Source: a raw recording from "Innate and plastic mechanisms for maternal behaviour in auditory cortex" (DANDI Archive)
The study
Mouse pups away from the nest emit ultrasonic distress calls, and virgin females can learn to retrieve them while co-housed with a mother and litter. The authors imaged excitatory or inhibitory neurons in the auditory cortex of female mice during pure tones, pup calls and tempo-morphed calls, to ask how much call sensitivity is innate and how experience and oxytocin shape it.

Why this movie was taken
It belongs to an imaging control. Mouse NV120 (C57BL/6) is a pup-naive virgin never co-housed with pups, imaged on three consecutive days while hearing calls; this is day 2. Prototypical calls (the most common interval between syllables) were played, but sound times are not stored. In vivo two-photon imaging of a calcium indicator (not named) in excitatory neurons; cells brighten as calcium rises with firing. One grey panel, 3.9 frames per s, 0 to 58.62 s, cut from raw frames 599-832 of 1220. A 1.3 s running mean and spatial smoothing blur brief events; flickering grain is photon noise. Motion and bleaching are uncorrected. Contrast is fixed; scale and orientation are unknown. The clip was not chosen for its content and may be uneventful.

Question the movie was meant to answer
Do excitatory neurons in a naive female's auditory cortex change in brightness while prototypical calls are played, and does repeated exposure under the microscope alone alter this across days?

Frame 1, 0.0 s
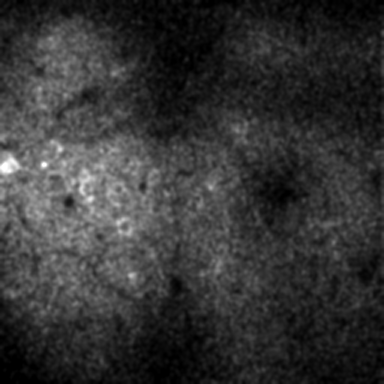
The excitatory neurons of this pup-naive female's auditory cortex sit within a dense mesh of dendrites and axons, and most appear to be at low resting calcium. Several cell bodies show as thin rings only slightly brighter than the surrounding neuropil, as expected if the indicator fills the cytoplasm but stays out of the nucleus. When such a neuron fires, calcium enters through voltage-gated channels and the indicator brightens, then fades over hundreds of milliseconds or longer as pumps clear it. Sparse firing is typical of superficial auditory cortex in other studies, so few cells may respond to any one call.

One cell at the tissue edge of the field is bright throughout its body; it could be firing, or it could simply hold much indicator or be unhealthy, which a single frame cannot settle. The compact bright spot beside it is probably a process cut in cross-section. Small dark holes are probably capillaries or unlabelled cells, and the broad dim zones probably lie under surface vessels or express weakly.

Pup calls should drive auditory thalamus and then these neurons through excitation shaped by local inhibition. The experiment asks whether calls alone, without co-housing, evoke or alter that response; with no sound times, brightening here cannot be tied to a call.

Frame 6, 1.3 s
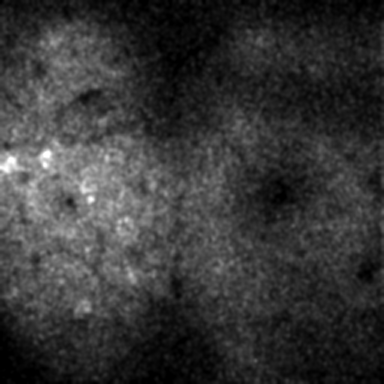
One neuron probably fires: the body just above the compact spot beside the bright edge cell lights up from about 0.5 s and reaches roughly 1.7 times its resting brightness by 1.3 s. A rise within a second, confined to one small body, suits a burst of firing that loads the cell with calcium. The capillaries and dark holes around it keep their contrast and the compact spot stays where it was, so a change of imaging depth is a poor explanation. The flicker in the outlines of the ring-shaped cells is no larger than photon noise gives for such dim structures, so I do not read it as movement or firing.

A second body, in the lower tissue, begins to brighten at about 1.0 s. The neuropil around the first cell also rises by about 4% near 1.0 s, as summed activity in many dendrites and axons would do. A pup call could drive this together, but so could spontaneous activity, and no sound time can decide.

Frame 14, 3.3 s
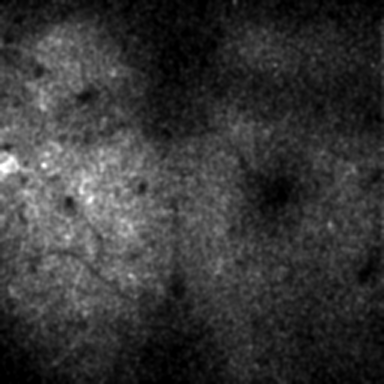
The calcium rise in the neuron above the compact spot clears: the body is down to half its peak increase by about 2.0 s and close to rest by 2.3–2.6 s. Pumps and buffers could clear calcium at this rate, and the running mean would round off a faster fall. Its surroundings hold steady meanwhile; the long curved capillary below, the dark holes and the edge cell keep their contrast within photon noise, so the cell fades in place rather than leaving the plane.

The body in the lower tissue peaks at about 1.5 s, near 1.8 times its resting brightness, and fades by about 2.8 s. It lags the first cell by only a few frames, so both may share an input, though chance overlap is possible. The ring-shaped neuron shows no transient. The compact spot remains after the body has faded, so it behaves as a separate structure, probably a process. The edge cell's steady brightness suits high indicator content better than a brief burst.

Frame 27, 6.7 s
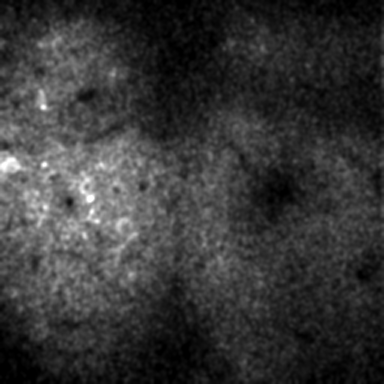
The tissue is quiet for most of this interval, and then dendrites begin to fill with calcium at its end. Until about 6 s none of the neurons I have been following brightens beyond photon noise, and the ring-shaped neuron, the capillaries and the dark holes keep the same average contrast.

Between about 6.2 and 6.7 s short bright segments appear together beside the ring next to the dark hole and across the hole, and a small body with a tapering process brightens in the upper tissue. These thin segments are probably dendrites. Their joint appearance while nearby capillaries stay put fits calcium entering several branches at once, as happens when one neuron's arbor is depolarised or when several cells share an input. The neuropil around them also rises by several percent.

The edge cell and the compact spot do not change measurably. The cell's slightly paler middle is weak evidence that its nucleus excludes indicator.

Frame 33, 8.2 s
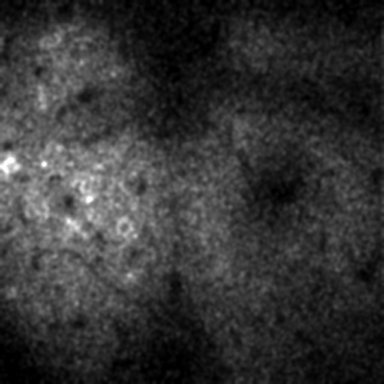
A group of dendrites lights up in a coordinated calcium event. Segments radiating around the dark hole, and a thin curved process under the ring-shaped neuron, peak together at about 7.4–7.7 s at roughly 1.4 to 1.7 times their resting brightness, and most fade by 8.2 s. Another segment well away from the hole, across the nearest dim band, peaks at the same time. The small body with a tapering process in the upper tissue peaks slightly earlier, near 6.9 s. The long capillary and the dark hole keep their contrast throughout, so a depth shift does not explain the event.

The branches may belong to one neuron whose soma lies outside the plane. In visual cortex, apical tuft branches of a single layer 5 cell usually brighten together (PMC6974354). Several co-active cells would look similar, and these branches cannot be traced to a soma here.

The thickest segment, below the hole, outlasts the others, probably because it took in more calcium or kept firing. The ring-shaped neuron and the compact spot show no transient.

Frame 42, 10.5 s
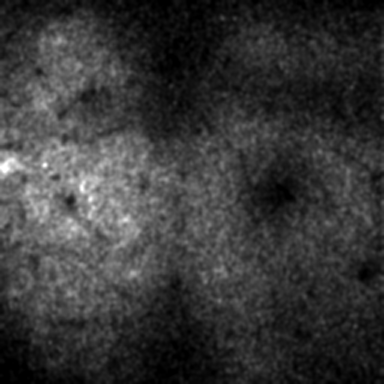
The dendritic calcium mostly clears, but the thickest segment below the dark hole does not fully return to rest. It falls from about 1.5 times its resting brightness at 8.2 s to about 1.3 times near 9.0 s, then begins a smaller second rise from about 9.7 s that is still present at 10.5 s. Renewed input to the same dendrite would do this. The hole beside it stays dark and the capillaries keep their contrast, so the segment changes in a stable plane.

The ring-shaped neuron looks diffuse around 9.7 s, but its total brightness varies by only about 4%, no more than a nearby patch of neuropil. Photon noise can break up a ring this dim, so its blurred outline does not mean that it left the plane or fell silent. The bright spot at the lower rim of the neuron beside the hole is likewise steady within noise.

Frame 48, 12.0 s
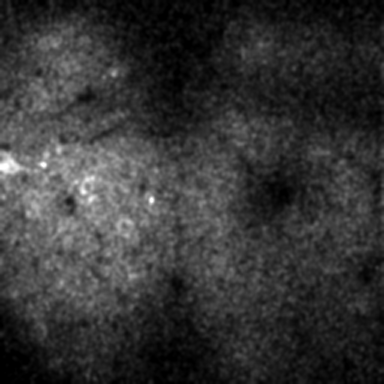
Two separate sites show calcium rises. A compact spot beside a dark gap brightens from about 10.8 s and reaches nearly twice its resting level by 11.8 s; its small size suggests a dendrite or other process. The neuron above the older compact spot brightens again, to about 1.4 times rest at 11.3 s, and is fading by 12.0 s. Its first rise peaked 10 s earlier. The recurrence at the same place, with vessels unchanged around it, strengthens the case that this cell fires.

The neuropil rises too, by about 8% near 11.0 s, across a wide part of the field. A shared input would produce this, and a pup call is one possibility; spontaneous network activity is another.

The ring-shaped neuron and the neuron beside the dark hole show outlines that come and go only as much as photon noise allows, with no transient. The edge cell tapers into a process on the side toward the compact spot, but that process does not visibly join the spot.

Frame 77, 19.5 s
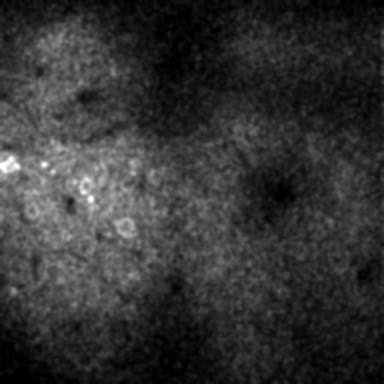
The process beside the dark gap stays loaded with calcium for over a second and then clears. It remains above about 1.6 times its resting brightness until about 13.3 s, has lost half its increase by 13.8 s and is near rest by 14.6 s. So long a plateau suggests repeated firing or sustained input rather than one spike. The vessel-like line above does not fade with it beyond photon noise, so the process probably dims in place.

A different spot, in the tissue near the broad dark zone, brightens to roughly 1.75 times rest around 14.6 s and fades by about 16.4 s, probably another process. Otherwise the tissue is quiet, and the neuropil stays low from about 13 to 17 s.

The ring-shaped neuron keeps its ring around a dark nucleus with no transient. Small changes in its width, in the neighbouring rings and in the edge cell's paler centre lie within photon noise, so they do not show a new depth. The edge cell's paler centre still argues weakly against an indicator-filled nucleus.

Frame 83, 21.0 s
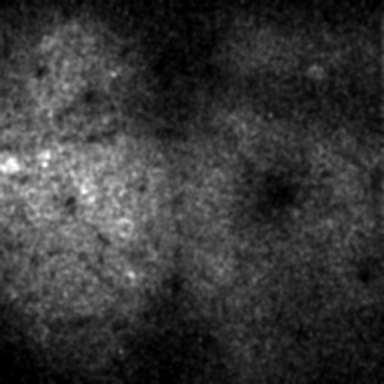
Two widely separated neurons begin to fire almost together. The body above the older compact spot starts to brighten at about 20.7 s and reaches 1.6 times rest by 21.0 s. Over the same frames a body in the dim upper zone climbs to nearly twice its resting brightness. Calcium entry after firing suits both rises. The vessels and dark holes between them keep their contrast, so both cells brighten in a stable plane, and a common input is likely. Whether that input is a pup call cannot be known here.

The cell above the spot is also repeating itself, about 10 s after its rise near 11.3 s, which fits a regular drive better than isolated chance firing.

The faint rings around the dark hole, the edge cell's centre and the spot in the lower tissue vary only within photon noise, and the ring-shaped neuron shows no transient.

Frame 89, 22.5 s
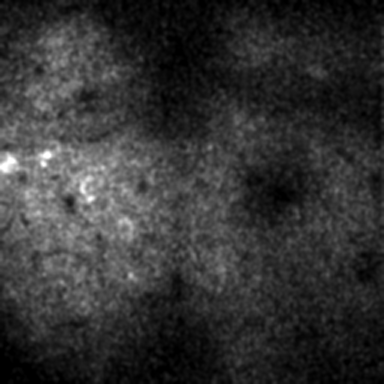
The two co-active neurons reach their calcium peaks together. Between about 21.5 and 22.0 s the body above the older compact spot is at about 1.9 times its resting brightness and the body in the dim upper zone at about 2.2 times; by 22.5 s both have eased to about 1.7. Fast loading followed by a slower fall is the expected shape of a calcium transient after a burst of firing. A body in the lower tissue also brightens again, to about 1.5 times rest near 21.8 s, and the neuropil around the first cell rises by about 7% at 21.5 s.

So many sites peaking together points to shared input across this patch of cortex. A call could supply it, as could a spontaneous upswing in network activity.

The capillaries, the dark hole, the ring-shaped neuron and the neuron beside the hole keep their average contrast, and their changing outlines are within photon noise, so movement does not account for the rises.

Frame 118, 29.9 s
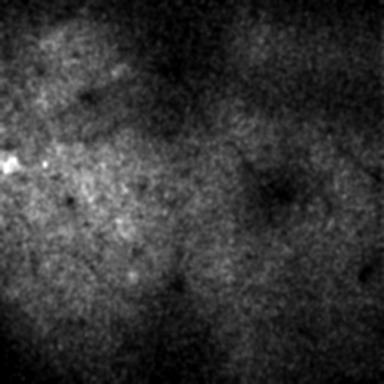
The two co-active neurons clear their calcium and fall quiet. The body above the older compact spot has lost half of its increase by about 23.0 s and is at rest by about 24.6 s; the body in the dim upper zone follows a similar course. The neuropil also dips about 5% below its usual level near 23 s, so activity falls across the area. Inhibition or a depleted drive could follow such a burst, though I cannot tell which.

A compact spot below the edge cell then brightens from about 26.4 s, reaches nearly twice its resting brightness at 27.1 s and fades by about 28.2 s. It is probably a dendrite or another process taking in calcium, since nothing around it changes position or outline beyond photon noise. A weaker rise occurs in the lower tissue at the same time.

The ring-shaped neuron and the neuron beside the dark hole show no transient. Their sharp and blurred moments are what noise does to dim rings.

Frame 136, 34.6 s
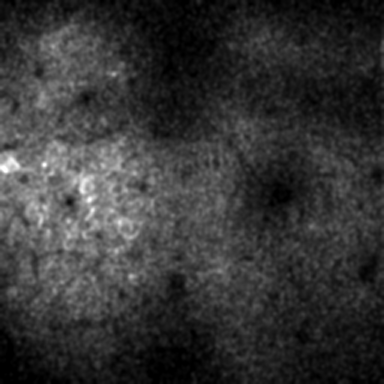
The neurons are mostly quiet here, and dendrites become active again only at the end. Near 31.6 s the body above the older compact spot and the body in the dim upper zone each rise by about 15%, together with a small rise in neuropil. This comes about 10 s after their strong transients, but it is close to the noise and I would not rely on it.

From about 34.3 s dendrite-like segments brighten weakly around the dark hole, in the same branches that lit up near 7 s, with the neuropil rising by about 5%. The recurrence of one set of branches while the capillaries stay unchanged fits repeated calcium entry into the same arbor. The response is weaker than the first, as fewer spikes or weaker input would give.

The ring-shaped neuron alternately looks tight, open and faint, and the neuron beside the hole shows a crescent, but their total brightness stays within photon noise, so neither shows firing.

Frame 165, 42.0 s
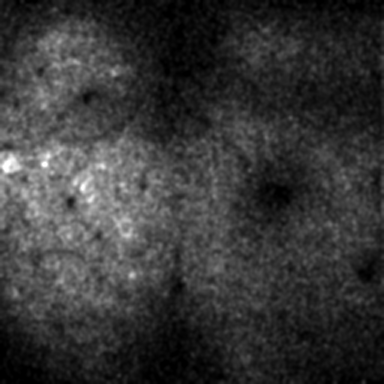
Calcium rises at different sites in turn while the tissue itself stays put. The dendrites around the dark hole peak weakly near 35 s and fade by about 35.8 s. The process beside the dark gap then brightens twice, to about 1.5 times rest at 36.1 s and about 1.8 times at 37.6–37.9 s, with a dip between, and is fading by 38.7–38.9 s. Two bursts of input would produce this, and the capillary below, whose contrast stays within noise, gives no support to movement.

From about 41.5 s the neuron above the older compact spot brightens again, to about 1.4 times rest at 42.0 s, as the neuropil rises by about 5%. This is about 20 s, or two of its earlier intervals, after its peak near 21.8 s. The neuropil also swells near 35.1, 38.7 and 42.0 s, about 3.5 s apart. Such spacing could reflect regularly presented calls, but an intrinsic slow rhythm is equally possible without the sound times.

The ring-shaped neuron shows no transient.

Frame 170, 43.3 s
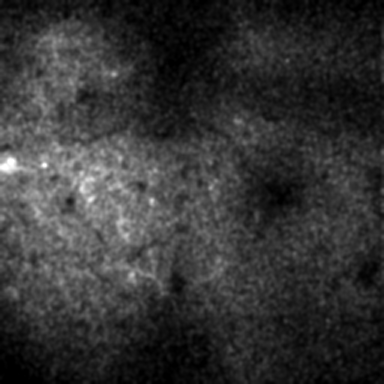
The neuron above the older compact spot clears a small calcium load: it eases from about 1.4 times rest at 42.0–42.2 s to about 1.25 times at 42.8 s and goes on fading. The event is weaker than those near 1.3 and 21.8 s, which suggests fewer spikes.

As it fades, other processes brighten. The spot beside the dark gap rises modestly, to about 1.3 times rest, and a curved process emerges in the lower tissue from about 42.7 s and is brightening at 43.3 s. Its thin, winding shape suggests a dendrite or axon taking in calcium. The long capillary keeps its contrast, so these processes are probably lighting up rather than entering the plane.

A thin process leaves the edge cell on the side facing the compact spot, but it appears to pass beside the spot, so I have no good evidence that they are one cell. The ring-shaped neuron and the neuron beside the hole change outline only as photon noise would allow.

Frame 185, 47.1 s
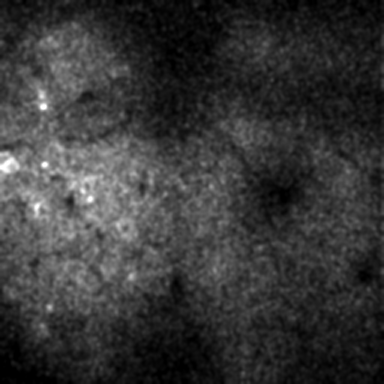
Several separate sites take in calcium together at the end of this interval. From about 46.6 s the small body with a tapering process in the upper tissue, a patch across the dark hole and a compact spot near the lower tissue edge all brighten. By 47.1 s the upper body is about 1.5 times its resting brightness and the lower spot about 1.9 times, both still rising. The upper body also brightened near 7 s. The capillaries, the hole and the edge cell stay the same within photon noise, so shared input is a better explanation than a change of depth. A call could provide it, but so could spontaneous activity.

Before that, the curved lower process fades by about 44 s. A small spot in the tissue above the ring-shaped neuron brightens from about 44.8 s to roughly 1.7 times rest and fades by 46.3 s, as a brief dendritic calcium event would.

The ring-shaped neuron again shows no transient; its ring blurs and sharpens within noise.

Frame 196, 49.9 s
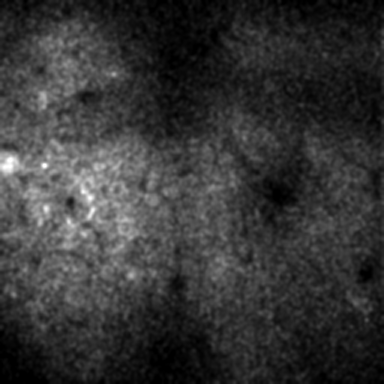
The co-active group peaks and then a second set of dendrites follows. At about 47.9 s the small upper body with its tapering process reaches about 1.8 times rest, the spot near the lower tissue edge about 2.2 times, and the patch across the dark hole and a faint ring-shaped body near that lower spot about 1.6 times. All fade between 48.4 and 49.4 s. Sites so far apart rising and falling together in a stable plane suggest shared firing. The upper spot fades slightly before its tail, as calcium clearing unevenly along a neuron could do.

From about 48.9 s the dendrite-like segments around the dark hole brighten again, with the curved process under the ring-shaped neuron, to about 1.3–1.5 times rest by 49.9 s. These are the branches active near 7 and 35 s, so the same arbor is probably recruited again. A body in dim tissue far from these cells also brightens, to nearly twice its resting level near 49.7 s.

The ring-shaped neuron and the compact spot show no transient.

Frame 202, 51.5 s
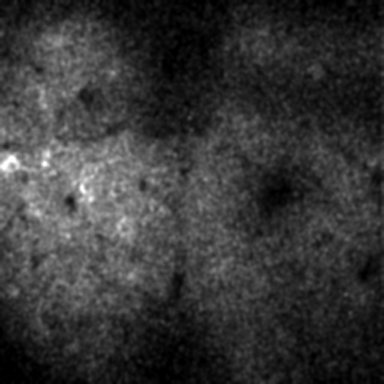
The dendrites around the dark hole clear their calcium, and two distant neurons begin to fire again. The segments fall back over 50.2–50.9 s, as does the far body in the dim tissue. The hole and the capillaries keep their contrast meanwhile, so the branches fade in place.

From about 51.2 s the body in the dim upper zone and the body above the older compact spot start to rise together, reaching about 1.6 and 1.4 times rest by 51.5 s. The same pair rose together at 20.7 s. Repeated joint onset, with nothing in the vessels to suggest a shifted plane, makes shared input to these two cells the likelier reading. The latest rise of the cell above the spot again follows an earlier one, near 42 s, by about 10 s.

The edge cell and its process are unchanged beyond noise, and the ring-shaped neuron shows no transient.

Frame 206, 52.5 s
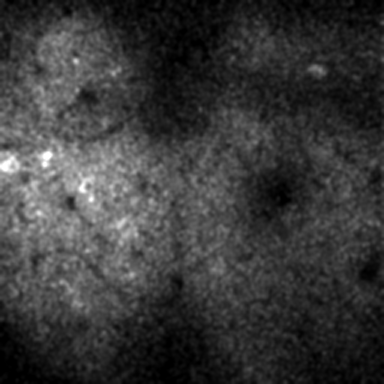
The two distant neurons fire together strongly. The body in the dim upper zone reaches about 2.5 times its resting brightness at 52.2–52.5 s, and the body above the older compact spot about 1.8 times at 52.2 s. The running mean stretches their rise, so the true onset may be sharper. The neuropil around the second cell rises by about 8% at the same time, and a small spot in the upper tissue also brightens, so this is a broad upswing with a few cells standing out.

The capillaries, the dark hole and the ring-shaped neuron keep the contrast they had between events, to within photon noise, so a revisited depth does not explain the pair. Shared firing does. This peak also falls about 10 s after the small one near 42 s and about 30 s after the strong joint peak near 21.8 s. Independent firing would seldom keep to such a spacing. A periodic sound could drive it, but without sound times so could an internal rhythm.

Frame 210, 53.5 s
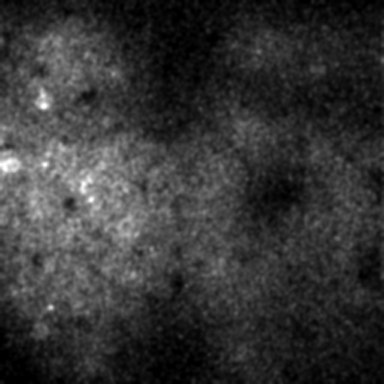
One co-active group hands over to another. The body above the older compact spot falls from about 1.8 times rest at 52.5 s to nearly resting level at 53.5 s, and the body in the dim upper zone falls from about 2.5 to 1.6 times. Calcium clearance at this speed matches their earlier decays. The curved capillary below is as clear at 53.5 s as before within noise, so the cells are not leaving the plane.

As they dim, the small body with a tapering process in the upper tissue and the spot near the lower tissue edge rise together from about 53.0 s, reaching about 1.6 and 2.0 times rest by 53.5 s. This pair also rose together near 47 s, and neither joined the other pair's transient a second earlier. The tissue therefore seems to hold at least two small sets of neurons or processes that become active at different moments. They could be tuned to different sounds or fed by different local circuits; the movie cannot say which.

The ring-shaped neuron shows no transient.

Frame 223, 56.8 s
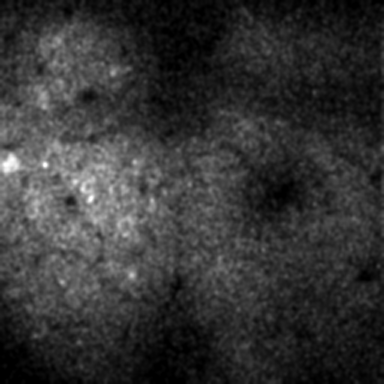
The second co-active group peaks and clears, and the tissue then falls quiet. The small upper body with its tapering process reaches about 1.8 times rest at 54.0 s, has lost half its increase by 54.5 s and is near rest by about 55 s. The spot near the lower tissue edge follows the same course, peaking at more than twice its resting brightness. Matching rise and fall at two distant sites fits a brief shared burst of firing. A further patch deep in the dim lower tissue brightens near 54.3 s, probably another process.

The capillaries keep their contrast through the fade, so the plane has not moved. The two bodies that fired near 52 s stay at or near rest, so they are no longer firing strongly.

The ring-shaped neuron and the neuron beside the hole vary only within photon noise, and I see no transient in either.

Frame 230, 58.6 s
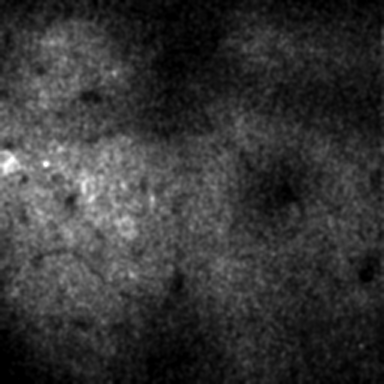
The neurons are largely quiet as the clip ends. The two bodies that fired near 52 s, the small upper body with a tapering process and the dendrites around the dark hole all stay close to rest. The process beside the dark gap begins to brighten at about 58.4 s, to roughly 1.3 times rest, but the clip stops before it can be called a transient.

The ring-shaped neuron, the long capillary and the bright spot at the lower rim of the neuron beside the hole look sharper or fainter from frame to frame, yet none differs from its usual level by more than photon noise. The edge cell keeps its brightness.

The last quiet stretch shows how sparse this activity is: a few bodies and processes have brightened repeatedly while the clearest ring-shaped cells never did. The silent cells may still respond to calls with signals too small for this noise level, and the active ones cannot be tied to calls without sound times.

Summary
Sound reaches these excitatory neurons through auditory thalamus and local circuits. Firing opens calcium channels, the indicator brightens, and pumps then restore low calcium. At 0.0 s most cells look quiet: dim rings around dark nuclei in a mesh of dendrites and axons, beside one bright edge cell.

Over 58.6 s the imaging plane is stable on the scale of seconds. The capillaries, the dark holes and the edge cell keep their contrast; the flicker of vessels and rings is mostly photon noise. Against this background a few sites show calcium transients. The body above the compact spot peaks at 1.3, 11.3, 21.8, 42.0 and 52.2 s, up to nearly twice its resting brightness, and the body in the dim upper zone fires strongly with it near 21.8 and 52.2 s. A small upper body with a tapering process brightens near 7, 47.9 and 54.0 s, the last two times with a spot near the lower tissue edge. Dendrites around the dark hole light up together near 7.5 s and more weakly near 35 and 49.9 s. A process beside a dark gap brightens near 11.8 and 36–38 s. The ring-shaped neuron shows no transient.

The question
In part. Some excitatory neurons and dendrites in this naive female do change in brightness while calls were reportedly played, and these changes are local calcium rises rather than movement. The frames at 1.3, 7.2, 21.8, 47.9 and 52.2 s show them best. Whether calls caused them cannot be settled, because sound times are missing. The cell above the spot fires at times separated by close to 10 or 20 s, a regularity random firing would rarely give, and the neuropil tends to swell about every 3.5 s, though that rhythm is less certain. A repeating sound could do both; so could an internal rhythm. The ring-shaped neuron may still have small responses hidden in the noise. One day-2 clip cannot show change across days.

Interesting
The body above the compact spot and the body in the dim upper zone rise and fall together although they lie far apart. Their brightness is closely correlated over the clip, so I am fairly confident of co-activity but not of its cause. Aligning both to sound onsets, and comparing silent trials, would test whether they share a call response.

The dendrites around the dark hole brighten as a set. In visual cortex, tuft branches of one layer 5 neuron usually do this together (PMC6974354), so they may be one cell's arbor. Confidence is moderate that this is dendritic calcium, low that it is a single cell. A depth stack tracing the branches to a soma, with sparse labelling, would settle it.

The pair near 52 s and the group near 54 s are active at different moments. They could be small sets with different sound preferences or separate local circuits; confidence is low. Sparse, cell-specific responses to sound are known in awake rat auditory cortex, where fewer than 5% of neurons fire strongly at any instant (PMC2214813). Repeated playback of single call types would show whether each set has its own preferred call.

